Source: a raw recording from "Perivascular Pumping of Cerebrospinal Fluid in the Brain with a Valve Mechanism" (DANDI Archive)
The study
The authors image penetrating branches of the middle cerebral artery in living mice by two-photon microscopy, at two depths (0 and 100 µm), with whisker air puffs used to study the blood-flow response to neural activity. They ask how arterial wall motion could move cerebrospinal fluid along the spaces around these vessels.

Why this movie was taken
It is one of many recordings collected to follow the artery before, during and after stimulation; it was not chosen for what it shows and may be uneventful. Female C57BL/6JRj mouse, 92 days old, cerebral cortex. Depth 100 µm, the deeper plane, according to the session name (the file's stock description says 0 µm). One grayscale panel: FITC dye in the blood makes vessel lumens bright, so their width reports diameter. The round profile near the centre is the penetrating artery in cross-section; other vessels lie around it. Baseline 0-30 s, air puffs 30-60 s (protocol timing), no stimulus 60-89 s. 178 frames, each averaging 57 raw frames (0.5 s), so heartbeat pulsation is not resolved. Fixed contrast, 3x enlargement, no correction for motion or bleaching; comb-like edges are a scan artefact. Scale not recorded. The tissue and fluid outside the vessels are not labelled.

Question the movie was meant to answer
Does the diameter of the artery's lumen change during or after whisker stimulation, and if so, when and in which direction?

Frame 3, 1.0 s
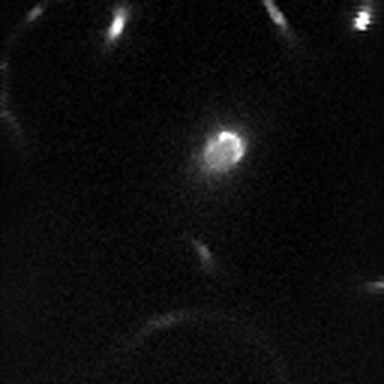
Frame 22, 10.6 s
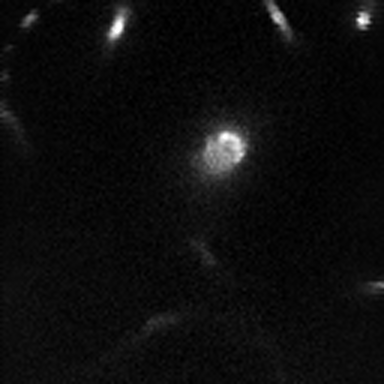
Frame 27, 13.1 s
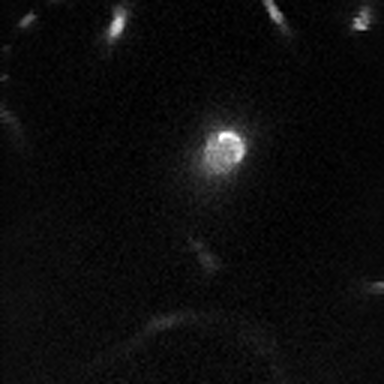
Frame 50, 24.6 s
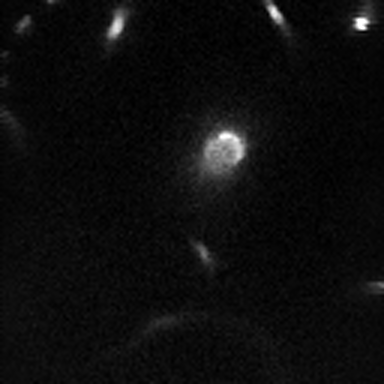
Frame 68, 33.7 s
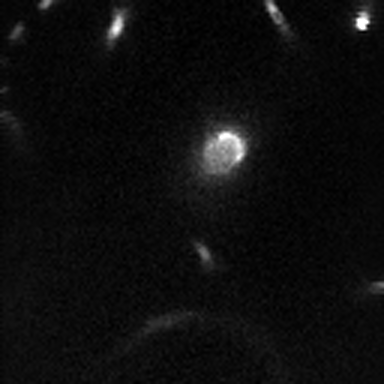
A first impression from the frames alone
Stalled capillary may meet a separately perfused limb at a hidden junction. Seen: the border course goes dark, carries short plasma pockets, jumps and fills, yet the faint limb beyond it looks lit and in nearly the same place in every contact-sheet frame. This holds in the stall (5-58 s), with a dark gap directly beside it (59.9, 60.9, 63.4 s) and when the border course is full (65.4-86.5 s). Known: in a single unbranched tube, dark red-cell groups should pass on into the next segment. Inference: the limb may be fed by another branch joining just outside the field, so the stalled vessel would be a side branch ending at a junction that still has flow. It could also be an unrelated vessel that only lines up with the first. The earlier notes treat it as part of one column. A stall confined to one arm of a junction would suggest that pressure balance or a plug in that arm holds it, not loss of flow downstream.

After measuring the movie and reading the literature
Stalled capillary beside a vessel that stays lit
In two films of one spot in a mouse brain, red cells creep, stop and jump in a small vessel while the segment that seems to continue it shows none of the gaps, so it probably carries other blood, but the films cannot show whether the two join.

Two tests this claim needs could not be run: a depth stack to look for a junction, and line scans or raw 113 Hz frames to see whether the limb flows. The junction is therefore untested. One vessel in one mouse was examined, in two recordings.

At the left edge of this cortical field a capillary curves down the border, and a fainter limb seems to continue it. In the border, red-cell gaps and plasma pockets creep for 35 s, jump at frame 73, hold until frame 117, then jump and fill; the limb is an unbroken lit band. The dark column reached the border's last stretch five times, about three independent. A deep gap crossed into the limb in 0 of 5, and the limb never fell below 0.73-0.83 of its median. In a control capillary of the same movie, one long gap ran into an equally faint tail and cut it to about a quarter. Simple transfer of the creep by 20-30 px would have darkened the limb to 9-21 grey levels; it stayed at 33-35. The other recording of this field repeats the steadiness.

A hidden loop could delay gaps. In the second recording the border flows after frame 52 and flickers along its length (0.21-0.23), while the limb flickers no more than when the border was stopped (0.092 against 0.099). In the control's tail the flicker stays at 0.22-0.25, though in the other movie. Half-second averaging could hide brief passages and flow direction, but not gaps held for seconds, and should not erase a flicker shared along one tube.

Several measurements go against this. The weak slope of limb on border is not evidence by itself, because it also declines along the single-tube control. The near limb dips 23% and 19% after two dark arrivals, at or above its null maximum of 19%. A partial correlation of 0.50 remains in the near limb, gone farther along. Shared motion and light spread can produce these links, but so could a real connection.

I conclude that the limb is probably not the next piece of the same column (about 85%, inference). The ridge leaves through the left edge at rows 113-115, which fits a junction outside the field (about 40%) or a separate passing vessel (about 45%). A rise at flow onset does not decide it.

Stalls beside capillaries that keep flowing are known (PMC12340613), and simulations relate neighbours' response to junction type (PMC8421069). The dataset record does not mention this capillary; the source paper could not be opened. What is left as new is a single case with its connection unknown.

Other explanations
1. One unbranched tube with a long hidden loop outside the field. For: only 15-25 px of creep enters before frame 73. Against: later jumps and a fill, and about 60 s of flow in rec_16006626 with no extra limb fluctuation. About 8%.
2. One descending tube whose gaps blur out. For: slope on the bright part falls along a single tube's faint tail too. Against: gaps and fluctuation remain strong in that equally faint tail; the limb's upper edge is sharp to a few pixels. About 7%.
3. Separate vessel that only lines up. For: ridge heads out of the field, brightness steps up at the meeting point, little shared modulation. Against: the near-limb link, if not an artefact. About 45%.
4. Hidden junction with a separately fed limb. For: as 3, plus the near-limb link and a near-limb rise when the border starts to flow, +10.8% at frame 123 in main and +17% at frame 53 in rec_16006626. Against: the farther limb does not step in main (-2.0%), another capillary rises 8.7% at the same moment in rec_16006626, and border light reaches the near limb. About 40%.
5. Stagnant plasma in the limb (compatible with 3 or 4). Not excluded at 0.5 s per frame.

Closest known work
Nearest: PMC12340613 (opened, passages): transient stalls in living mouse cortex with oxygen and flux. Same: nearby capillaries keep flowing during a stall. Differs: branch order was not measured; no stalled column followed to its end in the passages read. Left as new: only one vessel in which stalled or creeping gaps are followed to a segment that stays lit, connection unknown.
PMC8421069 (opened, passages): simulated single-capillary occlusion. Same: junction type decides what neighbours do; cessation in adjacent vessels is rare. Differs: simulation.
PMC10495839 (opened, passages): high-throughput stall detection; the words junction, branch and bifurcation returned no passage on segment ends.
PMC6750893 (opened, passages): red cells at capillary junctions, line scans and simulation. Differs: no stall case in the passages read.

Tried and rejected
Gaps advecting into the limb: no deep crossing in 5 arrivals, small near-limb dips in 2. Lagged border-limb correlation: no clear lag in main; zero lag only in rec_16006626, uninformative at 0.5 s. The weak slope of limb on border as proof of separate supply: dropped, because a single-tube control shows the same decline. Correlation of about 0.6 as proof of connection: rejected, since common motion and light spread explain much of it. Step at flow onset as proof of a junction: rejected. The 0 µm recording as a view of the junction: different plane. Control trace in rec_16006626: poorly fitted, not used.

